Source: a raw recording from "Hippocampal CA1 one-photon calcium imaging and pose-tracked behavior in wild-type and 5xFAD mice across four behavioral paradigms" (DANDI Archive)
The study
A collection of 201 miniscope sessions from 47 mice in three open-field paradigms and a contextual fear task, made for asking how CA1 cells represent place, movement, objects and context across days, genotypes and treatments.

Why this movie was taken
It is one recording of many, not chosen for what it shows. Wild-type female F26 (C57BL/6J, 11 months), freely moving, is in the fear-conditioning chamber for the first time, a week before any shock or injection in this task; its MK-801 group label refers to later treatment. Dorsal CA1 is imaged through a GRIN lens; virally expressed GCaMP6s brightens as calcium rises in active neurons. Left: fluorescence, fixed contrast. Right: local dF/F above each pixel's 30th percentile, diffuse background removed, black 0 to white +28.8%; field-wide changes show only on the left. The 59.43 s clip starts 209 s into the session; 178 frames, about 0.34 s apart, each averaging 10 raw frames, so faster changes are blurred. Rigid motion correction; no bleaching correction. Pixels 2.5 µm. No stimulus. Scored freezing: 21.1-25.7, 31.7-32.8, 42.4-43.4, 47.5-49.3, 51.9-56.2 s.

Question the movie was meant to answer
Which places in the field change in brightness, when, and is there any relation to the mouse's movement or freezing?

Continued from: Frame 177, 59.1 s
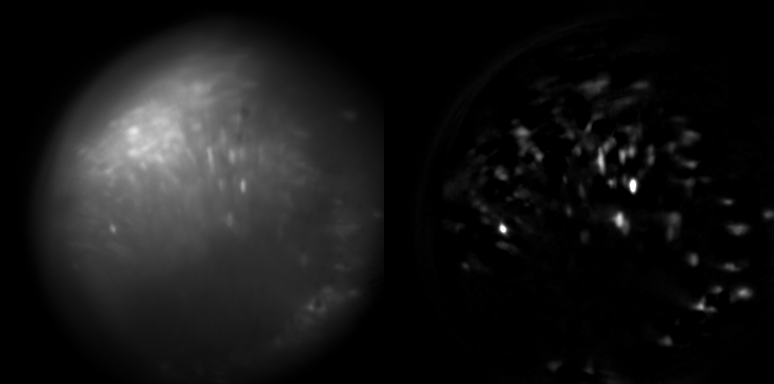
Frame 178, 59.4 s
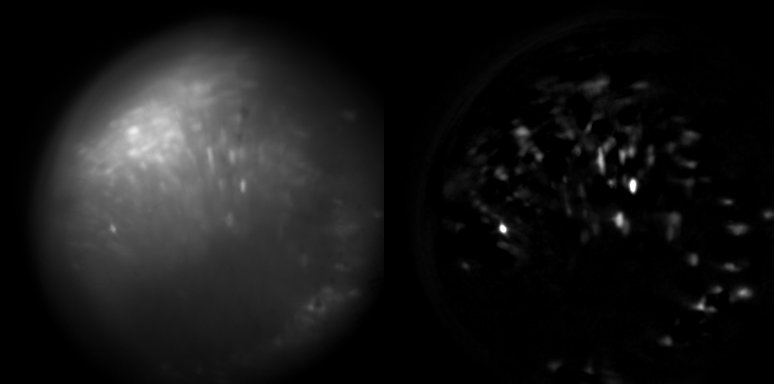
The active CA1 ensemble barely changes over this last third of a second, as expected when GCaMP6s signals outlast the spikes behind them. About three seconds after the final scored freezing bout, the lower mid-field soma and the compact cell near the lens edge remain the brightest. The first is slowly decaying in raw fluorescence, whereas the second is still climbing, so it is probably in the middle of a burst. The elongated neuron and the cell below the lower mid-field soma ease only slightly, too little to call a decay. Faint, thin streaks sharpen together between mid-field and the dense band, with only a small rise in raw fluorescence at two spots among them. Their simultaneous, weak appearance suits a small focus shift bringing processes into view, though a new burst in one or two cells is possible.

The clip therefore ends during movement or unscored stillness with a mixed set of active cells, much as it began. Single neurons gain and lose calcium in both scored states. A few have events that line up with the freezing bouts or their ends, but five bouts, without position, cannot show what drives any one of them.

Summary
Dorsal CA1 neurons integrate hippocampal and entorhinal input and fire sparse bursts. Spikes admit calcium, and GCaMP6s reports it as a slow signal that outlasts the firing. Throughout the clip, activity passes between individual cells. A round soma that starts among the brightest fades over the first 20 s. Mid-field neurons brighten in staggered succession at 4.7–13.1 s, then decay as cells in and below the dense band become active at 16.5–20.1 s. A different, ring-shaped soma in that band rises from 12.8 s and declines from about 31 s. A lower mid-field soma rises at 26.2–27.2 s and then bursts repeatedly until the end. A compact cell near the lens edge fires at 28.5 s, more strongly at 34.2–34.9 s, and is still active at the end. Beside it, a haze builds slowly at 32–38 s and fades by about 47 s, independently of tissue shifts. Changes in the lens-rim arc track body motion, and some diffuse signals that follow it are probably refocusing.

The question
The movie answers this partly. It clearly shows where and when cells change: mid-field at 11.1–13.1 s, around the dense band at 17.1–20.1 s, lower mid-field at 26.2–27.2 s, near the lens edge at 34.2–34.9 s and the upper row at 52.4–55.4 s. No field-wide rise or shutdown accompanies freezing, and single-cell onsets do not follow the 2 s body-motion index. Onsets are somewhat more frequent during freezing (about 6.4 against 4.6 per second), but shifting the bouts in time reproduces such a difference about one time in twenty. Two local patterns do line up with behaviour. A branched signal and its neighbouring soma beside the dark region have events in all five bouts, each starting inside a bout or within a frame of its onset. The lower mid-field soma shows the reverse, decaying or holding level during freezing and rising within about a second of every bout end, weakly after the fourth. Both were picked out after the fact from many sources, so five bouts, with no position trace, make them leads rather than proof of freezing, movement or place tuning.

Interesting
First, the lower mid-field soma has bursts after each bout, but also at 30.2 and 37.9 s. It could be movement-driven, have a firing field where the mouse goes after pausing, or be an interneuron. The burst times are well supported; the cause is not. Position- and speed-aligned, deconvolved activity across the full session and post hoc cell-type staining would help.

Second, the branched signal and its partner soma rise together six times, at about 22.8, 24.8, 31.6, 43, 49 and 55 s, while the lens-rim arc stays weak. The branches may be that neuron's dendrites or a coupled interneuron's; an astrocyte is possible under the CAG promoter but less likely given the sub-second rise. I am confident of the pairing, less so of the link to immobility. Testing all bouts in the session, and two-photon imaging with sparse labelling, would settle both.

Third, separated upper-row somata rise at 52.4–53.4 s during the fifth bout, with cells between them following by 55.4 s. This could be a state-linked ensemble or chance turnover. I am fairly confident of the onsets but not of coordination. Shuffled event times across many bouts, plus field recordings to detect ripples, would test it.

